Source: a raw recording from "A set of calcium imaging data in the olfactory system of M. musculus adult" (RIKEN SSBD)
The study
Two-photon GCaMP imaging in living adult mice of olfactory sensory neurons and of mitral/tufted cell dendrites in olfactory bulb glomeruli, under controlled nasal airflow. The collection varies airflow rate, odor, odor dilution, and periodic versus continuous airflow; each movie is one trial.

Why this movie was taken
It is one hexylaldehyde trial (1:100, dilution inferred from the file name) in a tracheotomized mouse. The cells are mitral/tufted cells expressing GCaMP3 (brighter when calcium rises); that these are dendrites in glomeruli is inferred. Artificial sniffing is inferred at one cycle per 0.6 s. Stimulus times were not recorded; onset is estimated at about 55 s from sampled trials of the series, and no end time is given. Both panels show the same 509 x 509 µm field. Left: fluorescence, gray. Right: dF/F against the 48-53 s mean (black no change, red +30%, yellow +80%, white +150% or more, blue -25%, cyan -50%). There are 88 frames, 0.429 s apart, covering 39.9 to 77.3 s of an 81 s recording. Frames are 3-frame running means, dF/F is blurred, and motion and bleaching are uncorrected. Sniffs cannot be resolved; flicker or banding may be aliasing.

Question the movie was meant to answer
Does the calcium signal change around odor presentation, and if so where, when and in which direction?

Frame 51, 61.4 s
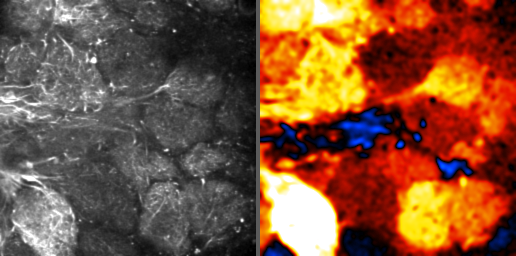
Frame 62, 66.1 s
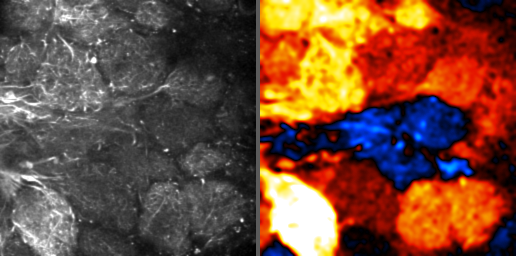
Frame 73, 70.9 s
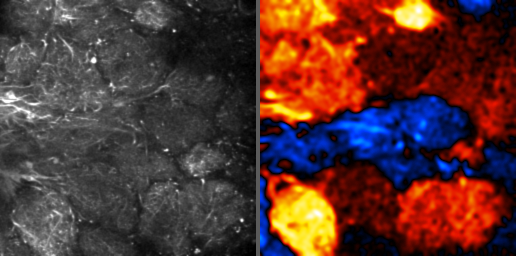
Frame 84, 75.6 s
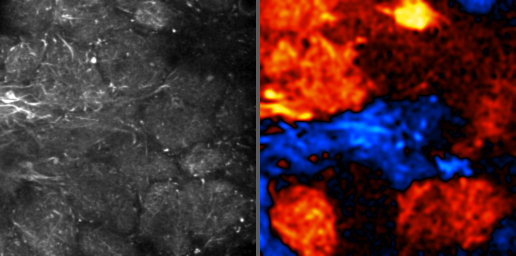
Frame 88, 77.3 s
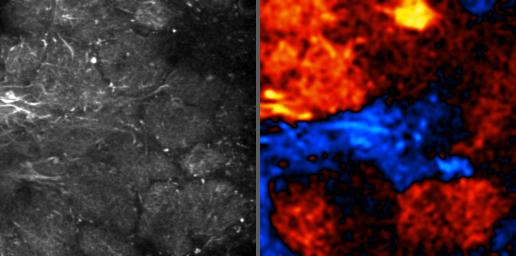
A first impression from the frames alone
One small glomerulus keeps rising through the apparent odor offset and stays high. Frames: this glomerulus is modest during the early broad excitation, stands out by 64.4 s, grows while others collapse after 67.4 s, and is the strongest responder in the field at 77.3 s. Notes measure about +120% near 70 s and +85% at the end. Its timing is opposite to nearly all neighbours. In other work glutamate input to some glomeruli outlasts the odor. Inference: slow receptor activation, retained odor, release from inhibition or self-sustaining dendritic excitation could explain it.

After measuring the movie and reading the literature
One smell-processing unit rises late and outlasts neighbours
In this single trial, 1 of 11 measured smell-processing regions responded weakly when the odor arrived, climbed for about 12 seconds, kept rising a little as the others faded at the apparent end of the odor, and was still the strongest relative responder when the movie ended; the cause is untested.

The tests that would fix the cause could not be run: no repeat, odor-free trial, valve times, receptor-terminal imaging or calcium-independent channel was available. What follows is one glomerulus in one trial.

When the odor arrives at about 55.5 s, 8 of 10 measured neighbours peak by 58 s. The small upper-margin glomerulus does not. Its first response, about +34%, is no stronger than the surrounding haze. From 59-60 s its tuft filaments brighten steadily, to +102% at 67.4 s and +121% at 70.4 s, with +86% left at 77.3 s.

Offset is inferred at 67.5-68 s, when the strongest glomerulus falls by nearly half. The target pauses, gains about another 20%, and ends at 94% of its pre-offset level; all 8 of 8 hand-placed neighbours still clearly active before offset end lower, at 2-56%. Rising during odor and again after offset occurs in 1 of 11 regions and in 4 of 236 responsive tiles, all in the target. Ramping during odor alone is commoner: 3 of 11 regions. So the observation is confirmed, with an earlier start and a slow final decline.

Some measurements weaken simpler claims. Another tile also rose slightly after offset. The target's slow decay is matched by two neighbours' residuals; the missing drop is what stands out. Image drift grows to about 0.4 pixel, and bright spots elsewhere change in both directions, so a local focus shift is unlikely but not excluded. Against it, one fixed outline and filament pattern more than doubles. Three-frame averaging, aliasing and bleaching cannot make a 12-second rise in one glomerulus.

Because the ramp starts about eight seconds before apparent offset, gradual recruitment of excitation fits better than a pure OFF response. PMC8059884, which I opened, reports slow facilitating input to mitral/tufted dendrites, slow post-offset returns, and slowly increasing responses recruited in weakly responding glomeruli at high concentration, with matching calcium. Slow, lingering sensory input is therefore my best account, about 55%. That step is inference.

Release from inhibition is the main rival. Levels run opposite to 7 of 10 neighbours, but smooth trends do that anyway, and frame-to-frame changes show no inverse coupling. Self-sustaining dendritic activity could lengthen the tail but not start the ramp.

Separate ON and OFF glomerular groups are also known (PMC13066794). What remains as new is the combination in one glomerulus, not its parts. The source paper could not be found or viewed, so it may already show this. Varying odor duration while imaging receptor terminals of the same glomerulus would decide.

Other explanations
1. Release from inter-glomerular inhibition, about 14% as main cause. For: levels run opposite to 7 of 10 neighbours during 58-67.6 s (r -0.69 to -0.98). Against: 3 of 10 are positive (0.20, 0.67, 0.83); smooth opposite trends correlate anyway; frame-to-frame changes show no inverse coupling (r -0.27 to +0.82, only 2 of 10 clearly below zero or near it). At offset only 3 of 10 neighbours show a bump, and they then decay. The target plateaus during the lower-left collapse. No causal test possible.
2. Self-sustaining M/T dendritic excitation, about 10%. For: no drop at offset. Against: it does not itself explain the ramp before offset; no presynaptic or electrical record.
3. Calcium build-up or slow GCaMP3, about 5%. Against: 8 of 10 neighbours peak by 58.0 s and one falls by nearly half in about 1.3 s. For: some neighbours' residual decays are slow.
4. Axial focus or tissue shift, about 7%. For: drift growing with time, falling texture correlation and mixed bright-spot contrast. Against: more than a doubling confined to one fixed outline with one filament pattern.
5. Pure OFF response, about 3%: ramp starts about 8 s too early, unless the inferred offset is wrong.
6. Averaging, sniff aliasing, bleaching, display, about 1%. Three-frame averaging smears events by about 0.4 s only; a 12-s ramp in one glomerulus is not a scan alias; bleaching lowers signal; both panels agree.
Other, about 5%.

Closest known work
PMC8059884 (opened), nearest. Same: glomerulus-specific slow facilitating rises, slow return after offset, recruitment of slowly increasing responses at high concentration, matched M/T calcium. Differs: 2-4 s odors, other odorants and indicators. Left as new: one glomerulus combining an apparent 12-s ramp with a further rise through offset to become the strongest relative responder; I did not see that stated in the passages read.
PMC13066794 (opened, passages): two-photon M/T glomeruli, 5 s odors, persistent OFF responses in ensembles nearly exclusive of ON ones. Differs: here the ramp begins during odor.
PMC3578271 (opened, passages): juxtaglomerular cell OFF responses tracked by varying odor duration; cell bodies, not M/T tufts.
PMC4585128 (opened, passages): glomerular output habituates after 30-s odor, linked to reduced input; opposite direction.
PMC11908152 (opened, passages): heterogeneous M/T concentration responses; no matching time course in those passages.
PMC3761593 (odor afterimage): not available. Matsumoto 2009 (persistent discharge): seen only as a citation; leads only.

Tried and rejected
- Repeat/absence test: no other movies, so not run.
- Disinhibition by correlation: level correlations strong in 7 of 10, but frame-to-frame correlations show no inverse coupling; not counted as support.
- Long decay constant as a unique feature: withdrawn, since two neighbours' residuals are as slow.
- 'Static punctum unchanged' as proof of stable focus: weakened, since 44 spots show mixed changes.
- Hand-picked regions: checked with 236 responsive tiles; the joint criterion picks only the target.
- Colour-scale clipping: retention repeated in the unclipped gray panel, same result.
- Haze: explains most of the first response, not the ramp.
- Pure OFF response: ramp starts too early.
- An automatic mask that spread to 1262 px was replaced by a disk.

